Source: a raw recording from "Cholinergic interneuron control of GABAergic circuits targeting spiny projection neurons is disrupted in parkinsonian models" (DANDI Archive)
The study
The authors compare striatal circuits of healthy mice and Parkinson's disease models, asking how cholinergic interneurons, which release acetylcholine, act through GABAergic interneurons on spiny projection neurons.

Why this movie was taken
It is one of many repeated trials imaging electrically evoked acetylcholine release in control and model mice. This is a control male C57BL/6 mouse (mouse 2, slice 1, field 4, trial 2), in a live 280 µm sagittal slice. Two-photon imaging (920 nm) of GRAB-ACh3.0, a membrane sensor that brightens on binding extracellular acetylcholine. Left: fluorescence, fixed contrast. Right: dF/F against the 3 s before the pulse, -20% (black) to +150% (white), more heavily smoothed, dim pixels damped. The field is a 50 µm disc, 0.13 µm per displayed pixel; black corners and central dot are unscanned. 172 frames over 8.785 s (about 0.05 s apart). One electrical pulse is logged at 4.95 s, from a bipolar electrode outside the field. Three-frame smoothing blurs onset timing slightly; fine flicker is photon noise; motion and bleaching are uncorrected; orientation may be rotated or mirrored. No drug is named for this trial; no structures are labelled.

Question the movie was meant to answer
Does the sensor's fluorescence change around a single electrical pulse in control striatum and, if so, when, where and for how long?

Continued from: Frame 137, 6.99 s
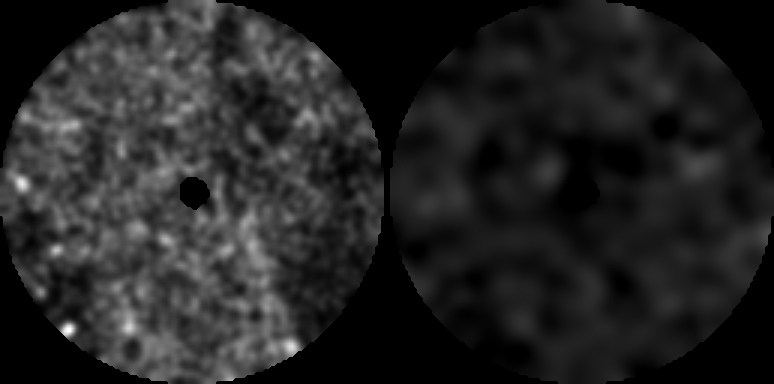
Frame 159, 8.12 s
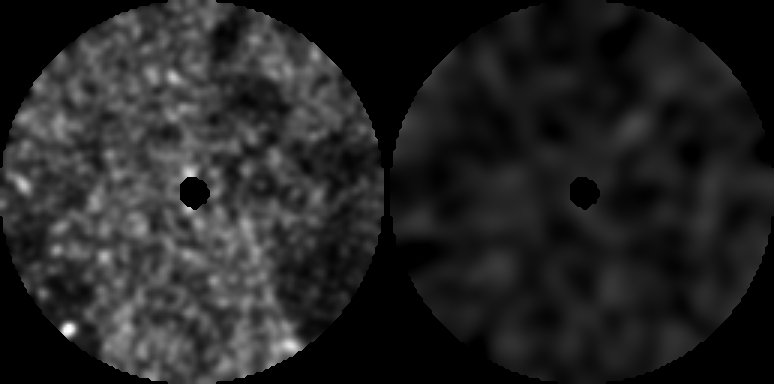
Acetylcholine in this patch shows no further resolvable change through about 3.2 s after the pulse, so the single evoked episode has no resolvable slow tail. The field average lies about 4% below the pre-pulse baseline and some 11% below its level at the start of the recording. This is a smooth decline without a step at the pulse or an undershoot after it, which fits modest bleaching and gives no sign of lasting tissue damage. Extracellular recovery need not mean the circuit has reset: muscarinic signalling through G proteins can outlast the transmitter, and this sensor cannot report that or the activity of GABAergic interneurons.

A pale patch in sensor-poor neuropil is still present at 7.19 s in nearly the same place as at 6.99 s, then gone by 7.35 s. It outlasted the smoothing, so a small local release is possible, but few photons make noise as plausible. The large dip beside the unscanned centre at 7.76 s disappears by 7.91 s, too fleeting and local for a pause in tonic acetylcholine. The rounded sensor-poor area remains recognisable, so the same tissue is being sampled.

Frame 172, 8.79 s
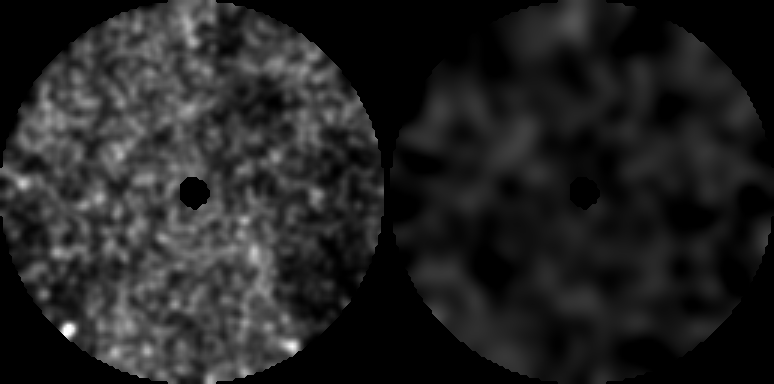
Acetylcholine in this patch shows no further release to the end of the recording, about 3.8 s after the pulse. The field average ends about 5% below the pre-pulse baseline, on the same slow decline seen throughout, so bleaching rather than a loss of tonic acetylcholine is the simplest reading. A dip beside the rounded sensor-poor area at 8.32 s and a pale patch near the unscanned centre at 8.43 s each vanish within a few frames. Neuropil at one margin pales on and off from 8.22 s and most clearly at 8.79 s; it is small, borders a sensor-poor gap and is probably noise. The final map is more mottled, perhaps because smoothing has fewer frames to average there.

The sensor-bearing band along the large sensor-poor border keeps reappearing, so it may be a real neurite or tissue edge.

Overall, one pulse evoked one field-wide acetylcholine transient, clear at 4.93 s, peaking at 4.98-5.03 s at roughly 40-60%, decaying with a half-life of about 0.11 s and lost in noise by about 5.6 s. That fits synchronous release followed by rapid hydrolysis and diffusion, but without drugs this trial cannot separate direct axonal excitation from recruited inputs, or show what GABAergic interneurons did.

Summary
Cholinergic interneurons are sparse, but their dense axons can bathe striatal neuropil in acetylcholine, which acetylcholinesterase and diffusion clear. From other work, it acts on muscarinic receptors, and on nicotinic receptors of dopamine axons and certain GABAergic interneurons, which can inhibit spiny projection neurons (PMC9142149). GRAB-ACh3.0 reports only the extracellular transmitter.

Until about 4.83 s this patch stayed at rest: local dF/F patches came and went with the timing of smoothed noise. A slow, field-wide dimming, about 12% over the whole recording, began at the start and is probably bleaching. A central rise of about 11% at 4.88 s became widespread at 4.93 s, its slight lead over the logged pulse fitting the three-frame smoothing. Sensor-rich neuropil peaked at 4.98-5.03 s at roughly 40-60% above baseline, decayed with a half-life of about 0.11 s, and was lost in noise by about 5.6 s. No resolvable second rise followed through 8.79 s. Near-synchronous release from many cholinergic terminals, then hydrolysis, diffusion and sensor unbinding, explains this best. The sensor-poor areas, probably cell bodies, fibre bundles or vessels, persisted throughout.

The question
Yes. The movie clearly shows that sensor fluorescence rises around the single pulse, and answers the rest partly. When: no transient before the pulse, a clear rise at 4.93 s, a peak at 4.98-5.03 s. Where: sensor-bearing neuropil across the whole field, with a small absolute rise over the rounded sensor-poor area and the dim edge, where ratios are noisy. How long: halved by about 5.14 s, mostly gone by 5.34 s and within noise by about 5.6 s, so roughly 0.4-0.65 s. Frame time and smoothing limit onset to about 0.05 s, and noise hides the exact end. One trial without drugs shows neither whether axons were excited directly nor how GABAergic interneurons responded.

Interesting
1. The signal halved about every 0.11 s while decaying, so raised acetylcholine lasted no longer than that and nicotinic signalling may be very brief. In other striatal slices, inhibiting acetylcholinesterase prolongs this sensor's evoked signal without raising its single-pulse peak (PMC13449880). The fast decay is fairly certain, its cause here less so. Test: average repeated trials, partly inhibit the enzyme and measure sensor unbinding at the slice temperature.

2. Neuropil within about 15 µm of the centre led the margins at 4.93 s, then fell first by 5.03 s. Three other control fields show the same disc, so rim-to-centre scanning around the pulse explains it better than denser axons or a travelling front. A fainter uneven pattern recurs in response frames that share no data, so the response is not perfectly uniform; release, sensor density or background could cause that. Confidence is high for the scan effect, low for local release. Test: correct for scan timing, see whether the fainter pattern repeats across trials, and stain for cholinergic axons.

3. No rebound or clear undershoot followed. The late map is about 5% below the pre-pulse baseline, but it continues a decline that was already under way before the pulse, so bleaching is the simplest cause. Tonic acetylcholine may add too little signal to reveal a pause. Confidence is moderate. Test: find the sensor's floor with a muscarinic antagonist, image without stimulation, and record cholinergic interneuron firing simultaneously.

